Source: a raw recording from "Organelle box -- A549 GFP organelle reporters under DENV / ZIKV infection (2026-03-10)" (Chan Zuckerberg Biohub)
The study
Live A549 human lung adenocarcinoma cells, each well carrying one GFP-tagged marker (NPM1, H2BC21, ACTB, SLC3A2 or G3BP1), were imaged in 3D every 6 h on a spinning-disk confocal in two uninfected wells, one Dengue-infected and one Zika-infected well. The collection allows organelle markers to be compared with and without infection.

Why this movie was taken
It is one field of uninfected control well B5, a reference for the infected G3BP1 wells; it was not chosen for any event. Left: GFP-tagged G3BP1, listed as a stress-granule marker, as a maximum projection that may not span the whole cell depth (gamma 0.7, reduced in size, fixed contrast; brightest parts can saturate). Right: label-free phase of the same field, one plane, reconstructed from brightfield. There is no nuclear or membrane marker. Scale 0.353 µm per pixel. Only 4 frames, at 0, 6, 12 and 18 h after the first; filming began a few hours after virus was added to the infected wells. Cells can move, divide or detach unseen between frames. No correction for bleaching, drift or focus was added.

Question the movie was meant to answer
Without virus, how is G3BP1-GFP distributed in the cells, and do its distribution or brightness, or cell number and shape, change over 18 h?

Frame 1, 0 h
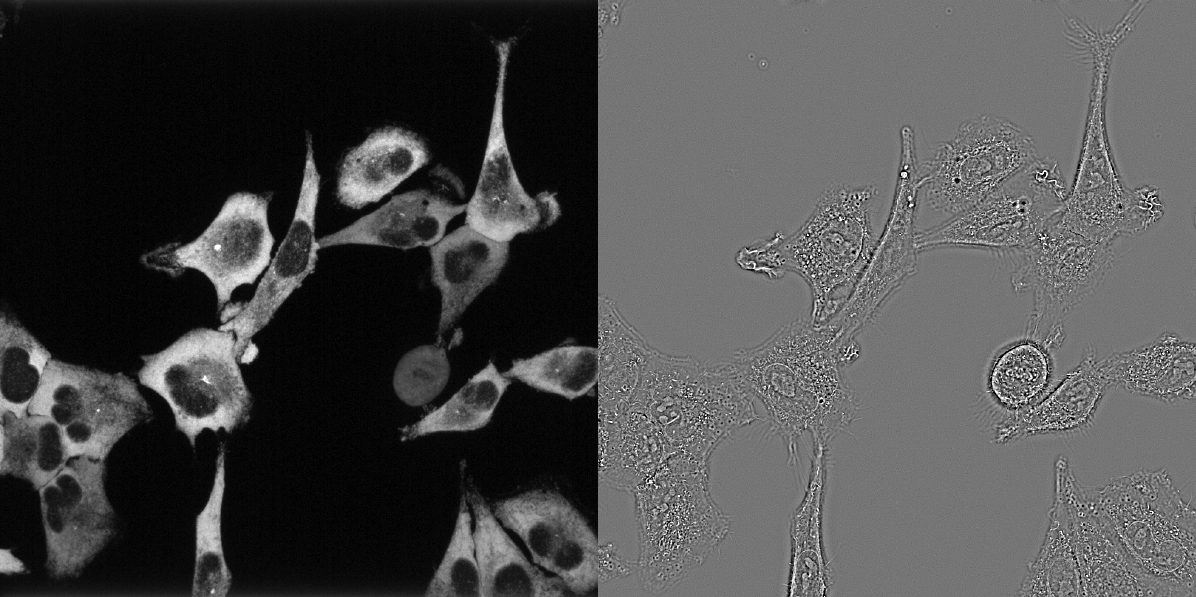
These A549 lung carcinoma cells carry GFP-tagged G3BP1, an RNA-binding protein that normally stays dispersed through the cytosol. From other work, when stress stalls translation, often through eIF2α phosphorylation, mRNAs run off ribosomes and G3BP1 binds them and condenses into many cytoplasmic stress granules. Dengue and Zika viruses can interfere with this response [PMC6613768], so these uninfected cells provide the baseline for G3BP1 distribution and for growth.

At the start the cells look largely unstressed: G3BP1 fills the cytoplasm smoothly and is largely excluded from the nuclei, which stand out as dark ovals. Several cells have lobed or multiple dark nuclear profiles, suggesting irregular or multinucleate cells. More than half of the cells hold a tiny focus, or a small cluster of them, near the nucleus; two are much brighter, one with a thin tail. One compact site per cell is unlike the scattered granules of a typical stress response; it could be a centrosomal accumulation, an aggregate or an autofluorescent lysosome, which this marker alone cannot resolve.

G3BP1 level varies from cell to cell, probably through differing expression and thickness. The sparse cells are spread or spindle-shaped, with protrusions suggesting active migration. One has rounded up, held by fine fibres. Its nuclear void is gone except for a faint G3BP1-poor central band, and phase shows chromosome-like texture in the same place, so it is very probably in mitosis, with its nuclear envelope open and chromosomes gathered at the centre.

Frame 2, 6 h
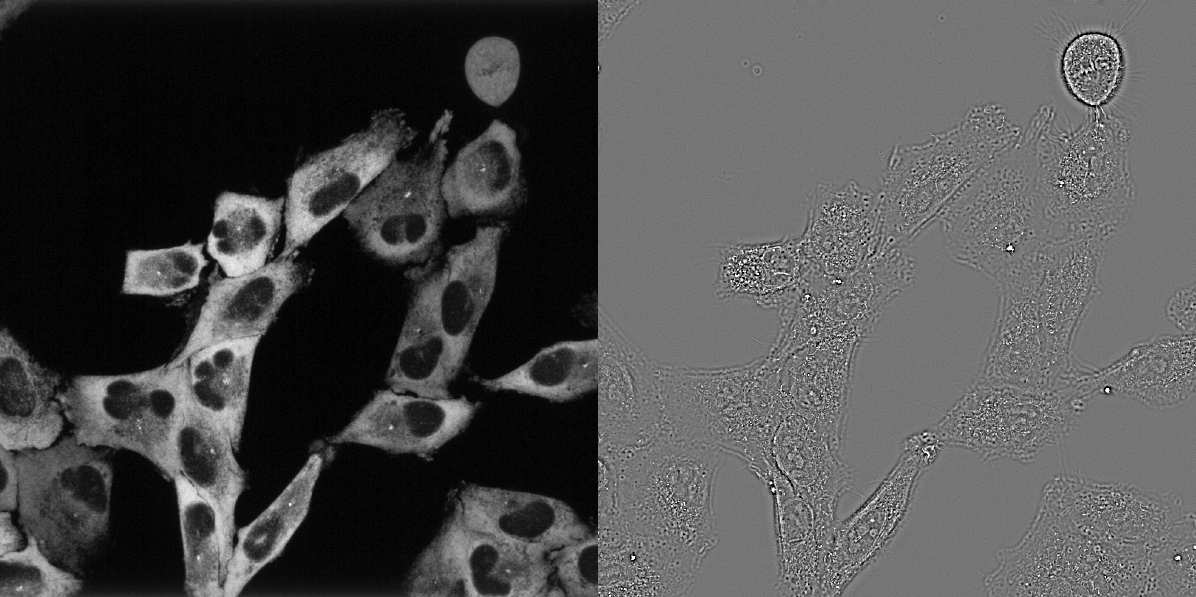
Without virus, these cells keep growing and migrating, and translation is probably not broadly stalled: G3BP1 is still smooth through the cytoplasm and low in the nuclei, with no field of scattered stress granules. The tiny G3BP1 puncta in several cells sit singly or in small clusters beside the nucleus, often facing its concave side in a dimmer zone. That position fits the organelle-rich area around the centrosome and Golgi, where membranes would displace cytosol, but the puncta could also be small aggregates or autofluorescent lysosomes.

The cells have moved extensively, and formerly separate ones now touch along narrow borders in a connected strand. Individual cells cannot be traced reliably across six hours. The earlier rounded cell is gone from its place, and two nuclei now lie close together nearby, possibly its daughters. Another cell has rounded up, held by retraction fibres; a faint G3BP1-poor central band suggests condensed chromosomes, so it is probably in mitosis. Lobed nuclei persist.

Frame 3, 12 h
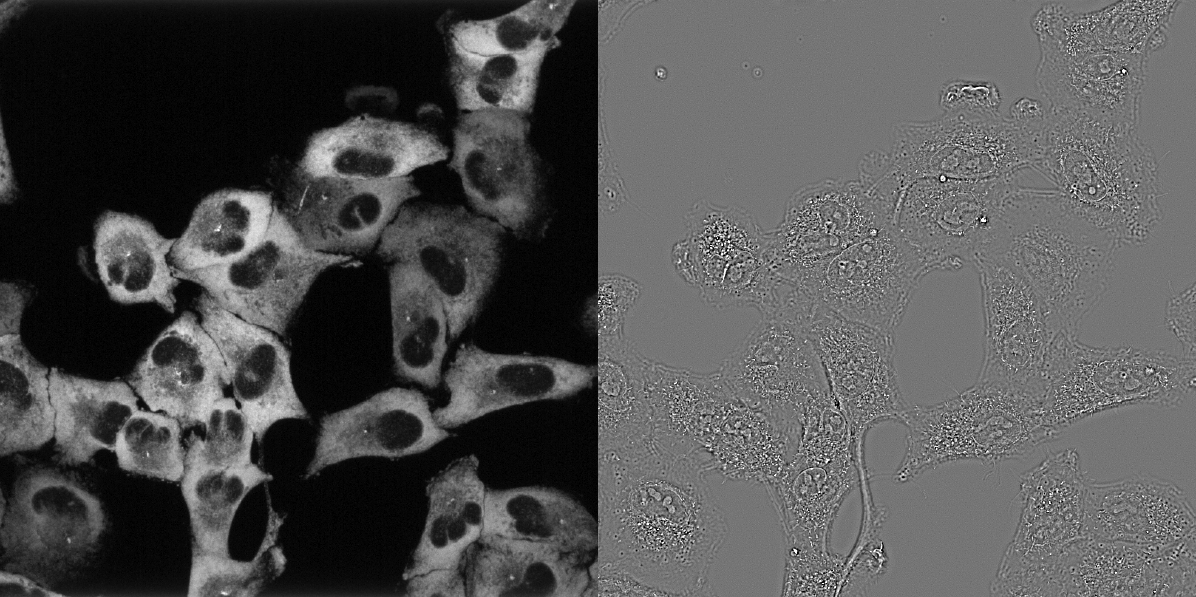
The uninfected cells are still dividing, spreading and crowding together. The mitotic cell seen at 6 h is no longer round; where it stood, two flattened cells with similarly bright G3BP1 share a narrow border. They are probably its daughters, which would support the mitosis reading, though the division itself fell between frames. The two closely spaced nuclei of 6 h now appear to lie in separate, equally dim cells with a visible border, as daughters of the first rounded cell would. The field holds slightly more cells, from division, migration across its edges or both. In the lower cluster a taut strand some 60 µm long, containing some G3BP1 and carrying a ruffled protrusion, runs past a gap between cells; it is too broad for a single retraction fibre and is probably a stretched cell margin or tail.

G3BP1 remains smooth in the cytosol, with no clear overall change in brightness and no scattered granules, so crowding has not triggered visible stress-granule assembly. Puncta still gather beside nuclei; one cell has a larger, irregular cluster in its nuclear concavity. A separate 9 µm streak in a dimmer cell follows a cell edge visible in phase, so it is probably a membrane fold rather than a G3BP1 condensate. Many nuclei indent toward the dimmer, puncta-bearing zone, consistent with centrosome- and Golgi-associated crowding shaping them, so some apparent multinucleation may be deep folding of one nucleus.

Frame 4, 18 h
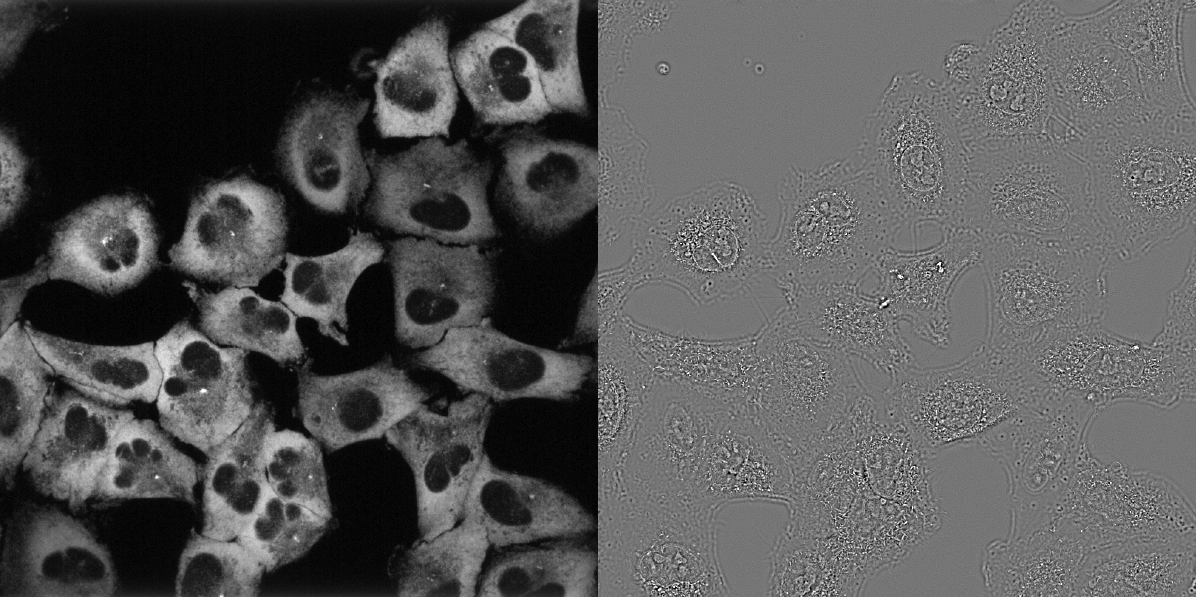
Over this last interval the uninfected cells keep rearranging and spreading, while G3BP1 stays soluble. They cover about 47% of the field instead of 38%, but their number rises only from about 29 to 31, so most of the gain probably comes from flattening and spreading. Some contacts have broken and others formed, and the long strand is gone. No cell is clearly rounded in mitosis. The two bright probable daughters of 12 h appear to be still side by side and still matched in G3BP1, so they have not dispersed as many neighbours have. In the lower cluster two similarly bright cells also meet along a thin curved border, each with a multilobed nucleus and a bright punctum. They could be recent daughters, though no division was captured.

Several nuclei show three or four rounded G3BP1-poor lobes, as a few did earlier, and one cell has a small, apparently separate round profile. Folding around the centrosomal region remains plausible, but fragmented or multiple nuclei, perhaps from faulty mitosis, cannot be excluded without a DNA marker.

G3BP1 shows no clear overall brightness change and no scattered granules, whereas in Zika and Dengue fields filmed the same way several cells hold many scattered bright granules by this time. The sparse juxtanuclear puncta, also present in other uninfected fields, are therefore part of the uninfected baseline, and should not alone be read as virus-induced stress granules.

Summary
G3BP1 is an RNA-binding protein that normally stays dispersed in the cytosol. From other work, it condenses with untranslated mRNA into granules when stress stalls translation. In these uninfected A549 cells it stayed smooth through the cytoplasm and low in the nuclei at all four times, so no strong stress response was seen, although this does not measure translation. At 0 h the cells were sparse, many spread or spindle-shaped, and one had rounded up with a faint G3BP1-poor centre, very probably in mitosis. By 6 h they had moved and joined into strands, two equally dim cells lay near its former place, and another cell had rounded with a G3BP1-poor central band, as condensed chromosomes would produce. By 12 h two flattened, similarly bright cells occupied its place, probably its daughters, and a matching pair was still side by side at 18 h. By 18 h the cells filled more of the field and touched many neighbours, and none was clearly rounded. Small puncta beside many nuclei were present throughout, and some nuclei were strongly lobed at every time.

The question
The movie answers it partly. All four frames show G3BP1 diffuse in the cytosol and low in interphase nuclei, with sparse juxtanuclear puncta and no scattered granules. Zika and Dengue fields filmed the same way do show scattered bright granules in several cells by 18 h, so similar granules should have been visible here. Median brightness over the cells falls only about 10% in 18 h, mostly by 6 h, and two other uninfected fields fall by about 9 and 15%; bleaching, cell flattening or a changing mix of cells could explain so small a drop. Cell number rises by my count from about 21 to 27, 29 and 31, edge slivers included. Division and migration both could contribute, and their shares cannot be separated. Covered area doubles, from about 23 to 47% of the field, so the cells also spread. Shape shifts from more isolated spindles at 0 h toward broader, crowded cells at 12 and 18 h. Granules that formed and dissolved between frames would be missed, and one field cannot represent the well.

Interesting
First, many nuclei have several rounded, G3BP1-poor lobes, often curved around a dim zone, and the other uninfected fields show them too. Deep folding around the centrosome and Golgi, or multiple nuclei after faulty mitosis, could explain this. Perinuclear vimentin is another candidate: it gathers at the concave side of misshapen nuclei in breast cancer cells, and A549 cells lacking it largely escape nuclear deformation during TGFβ treatment [PMC11647624]. The shapes are clear; their cause is uncertain. A DNA dye with lamin and vimentin staining in 3D, plus frames every few minutes through mitosis, would separate these.

Second, the puncta beside nuclei sometimes have a short tail or rod shape (0, 6 and 18 h). They could be centrosomes or cilia, aggregates of tagged protein, or autofluorescent lysosomes. The longer streak at 12 h is different: it follows a cell edge seen in phase and is probably a membrane fold. The position of the puncta is fairly clear, their identity unknown. Untagged cells, antibodies to G3BP1, pericentrin, ARL13B and LAMP1, and an arsenite-then-cycloheximide test of granule behaviour would help.

Third, G3BP1 brightness differs between neighbours, yet probable daughters match (12 h). Expression level may be inherited over a division or so, though similar thickness could also match them. Both rounded cells were also roughly a quarter to a third dimmer than their presumed daughters, so cell shape, or mixing with the nuclear volume in mitosis, probably alters the signal without any change in expression. My confidence is low. Lineage tracking with a volume marker would test it, and granule formation could then be compared between bright and dim cells.

